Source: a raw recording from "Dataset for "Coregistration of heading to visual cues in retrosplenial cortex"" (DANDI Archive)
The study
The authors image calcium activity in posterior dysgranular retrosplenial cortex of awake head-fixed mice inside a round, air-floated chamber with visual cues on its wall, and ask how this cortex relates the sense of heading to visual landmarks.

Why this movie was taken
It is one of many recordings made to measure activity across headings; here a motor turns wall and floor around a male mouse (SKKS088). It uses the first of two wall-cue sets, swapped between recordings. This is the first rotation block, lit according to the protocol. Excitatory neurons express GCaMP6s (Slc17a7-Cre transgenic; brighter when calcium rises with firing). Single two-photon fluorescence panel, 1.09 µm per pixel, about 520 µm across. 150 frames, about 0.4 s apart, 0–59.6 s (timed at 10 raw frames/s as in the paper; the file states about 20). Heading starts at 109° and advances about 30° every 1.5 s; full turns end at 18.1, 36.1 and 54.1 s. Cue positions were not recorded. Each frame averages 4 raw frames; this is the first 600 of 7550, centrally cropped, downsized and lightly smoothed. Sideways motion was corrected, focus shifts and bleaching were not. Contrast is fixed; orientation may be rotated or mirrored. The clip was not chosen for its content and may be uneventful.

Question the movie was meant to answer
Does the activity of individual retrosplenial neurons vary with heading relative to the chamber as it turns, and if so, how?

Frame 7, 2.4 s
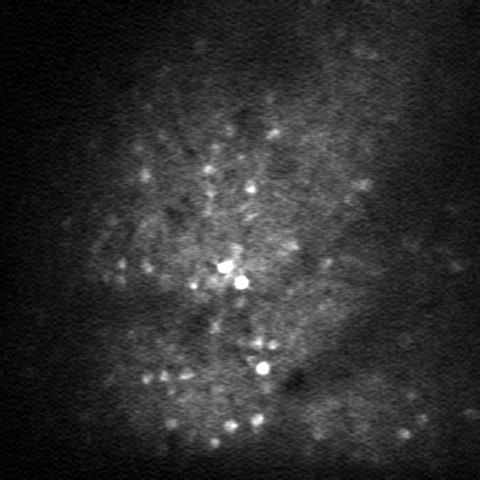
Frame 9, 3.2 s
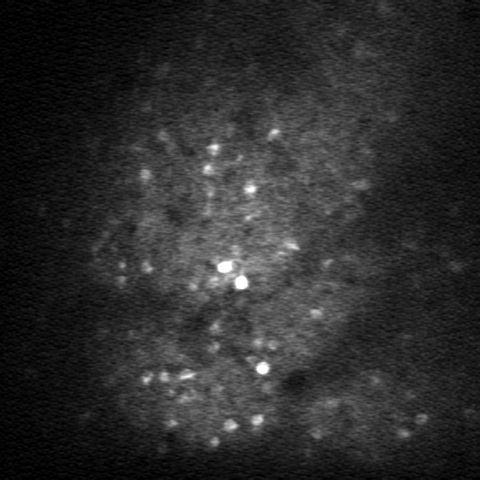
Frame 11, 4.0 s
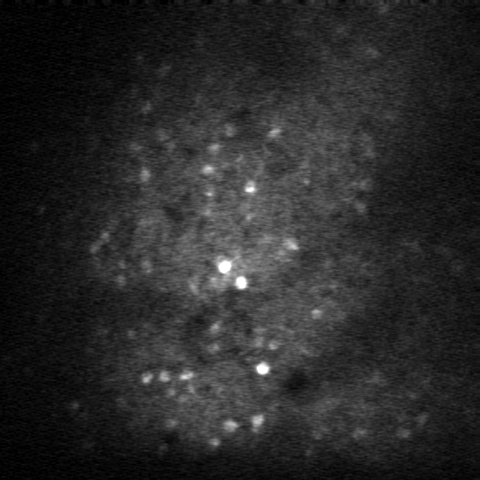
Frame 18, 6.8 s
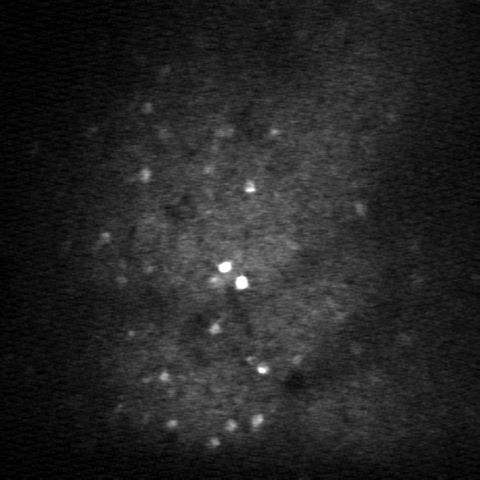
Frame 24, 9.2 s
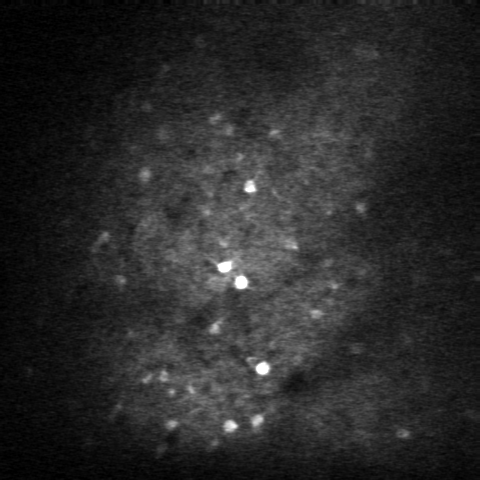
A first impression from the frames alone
One neuron behaves like a switch: absent, on for about 44 s, off, on again within 0.8 s. Frames: the soma is not distinguishable through 1.2 s, appears at 1.6 s and saturates by about 2 s. It stays clipped through more than two turns, fades to neuropil level by 49.2 s and is saturated again by 50.0 s, then weakens again by 59.6 s. Because it starts and returns near neuropil level, it is not simply overfilled with indicator or permanently calcium-loaded. Known: GCaMP6s alone decays over seconds, so a plateau this long needs renewed calcium entry. Inference: long two-state firing that outlasts full rotations, set by an internal state, movement or recurrent excitation rather than heading. Impaired calcium clearance or seizure-like single-cell firing is a rival.

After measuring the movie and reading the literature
Clipped display makes a bursting neuron look switched
One very active mouse neuron looks as if it is simply on for 44 seconds because the display cannot show its brightest changes; its dimmer edge shows about ten to twelve separate rises, although its calcium does stay above resting level for most of that time.

What cannot be tested comes first. There are no spikes, no pupil or running record and no unclipped file here, so why this neuron pauses is unknown. Heading dependence is unresolved.

The neuron is real and exceptional. It ranks first of 134 detected bright cells in this movie. It is indistinct at the start, bright by 1.6-2.0 s, close to its surroundings at 49.2 s and bright again by 50.0 s. Tissue texture stays equally sharp and shifts stay under 0.6 pixel, so focus or movement did not make these changes.

The look of a switch is mostly made by how the movie was produced. A fixed brightness ceiling cuts off the soma for most of the clip. Averaging four frames and light smoothing may soften fast changes, but cannot create a plateau of tens of seconds. The soma's rim stays mostly below the ceiling, and there the signal varies more than twofold inside the plateau. It shows 12 rises, or 10 after removing surrounding light, focus and shift. All exceed the largest rise in 60 cell-free rims. The rim is a fair stand-in, though imperfect: it follows the soma well in 40 of 47 other cells. At 24.4 s the cell had already fallen to about half its usual level, and its fade at 44-49 s is gradual, with a time constant near 3 s.

Some measurements favour the first reader. Calcium stays above its off level for about 45 s; with a low threshold that is one run of 46 s, and with higher ones it splits into runs of 22 s or less. The return at 50 s is abrupt. The need for renewed calcium entry therefore holds; a two-level state does not. My inference is a high-rate neuron whose slow calcium signals add up.

The same cell was matched in one other recording of this mouse. It again ranked first (of 59), again went nearly silent, and again showed separate rises, 5 of 7 above the cell-free maximum. In another same-mouse movie it could not be found. Long clipped runs occur in a few cells in four of five opened movies, but those were not checked at the rim.

In this movie the bursts do not repeat from turn to turn; in the matched recording they do, yet the two tunings disagree. With three turns the test detects no more cells than chance. Rises also coincide modestly with those of other cells, so a shared drive is possible.

The source paper deconvolves its traces because calcium signals are slow. The nearest opened work describes highly active cortical neurons that keep their activity level. Only one example cell in retrosplenial cortex is left as new.

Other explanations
(1) True bistable or persistent firing, about 10%. For: abrupt rise in 0.8 s, long elevation, near-silent epochs in 2 of 2 recordings where the cell was found. Against: graded levels and separate rises. Needed test, spikes or the unclipped raw trace over all 7550 frames: cannot be run here.
(2) Heading- or cue-locked peaks hidden by clipping, about 20% as a contributor (compatible with the best explanation). Main movie: turn-turn r -0.15 signal, -0.01 drive, -0.04 rise (p 0.53-0.69); vector strength not significant. Against my negative: rec_16005626 gives r 0.72, 0.66, 0.67 (p 0.0105, 0.0035, 0.0105), but tuning disagrees between movies (r -0.04 to -0.22; best offset of 300 deg, r 0.73, is post hoc). With 3 turns only 3/135 and 3/59 cells pass p<0.05, no more than chance, so the test has little power.
(3) Shared arousal or movement drive, open: correlation with mean of other cells 0.50 from frame 6, 0.31 over the clip; no behavioural trace. At the 50 s return others rise at the usual rate (0.22 vs median 0.21).
(4) Focus or lateral motion, <3%: texture and shifts are steady in both movies.
(5) Failed calcium clearance or overfilling, <5%: 3-5 s fades to near background, repeats in another recording.
(6) Seizure-like single-cell firing: untestable without electrophysiology.

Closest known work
Nearest opened: PMC8651654 (passages opened) - wild-type and amyloid-model mice contain highly active cortical neurons (>4 transients/min) whose activity level tends to persist over weeks. Same: a very active cell keeping that trait between recordings. Different: other mice, and no clipping issue; it counts transients per minute. Left as new: only a single-cell example in RSC, n = 1.
PMC10082791 (source; passages opened): same preparation and slow-indicator caveat; this cell not described.
PMC8060029 (passages opened): peak GCaMP6 dF/F rises about linearly over 1-5 spikes; supports summation; V1, no 40 s plateau in the passages read.
PMC10686558 (passages opened): RSC carries reward history with diverse time constants and, it states, as persistent population activity; task history, not single-cell calcium plateaus.
PMC7438634 (passages opened): stable visual and locomotor responses in RSC; no plateau in the passages read.
PMC8376248 (passages opened): ensembles in V1 of Slc17a7-GCaMP6 mice; no single-cell plateau in the passages read.
PMC11630621 (not opened; search abstract only): cholinergic plateau potentials and persistent firing in prefrontal slices; a possible mechanism.

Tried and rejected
Template fit: only three cells could be used to validate it, and poorly; event counting therefore uses the rim, tested on 47 isolated cells here (median r 0.72; 7 of 47 at or below 0.5) and 26 in rec_16005626 (median 0.82). Fixed-heading off-times: off at 109-132, about 238 and 14 deg, so not a fixed heading in this movie. Three events per turn: third harmonic 0.46, p 0.27. Lag-48 autocorrelation bump r 0.35, but one turn is 45 frames (r 0.17, rank 0.26). Re-finding in rec_16005629: weak match (0.26 against 0.12) and no clear soma. Two rises (13.2 and 37.2 s) did not survive nuisance regression.

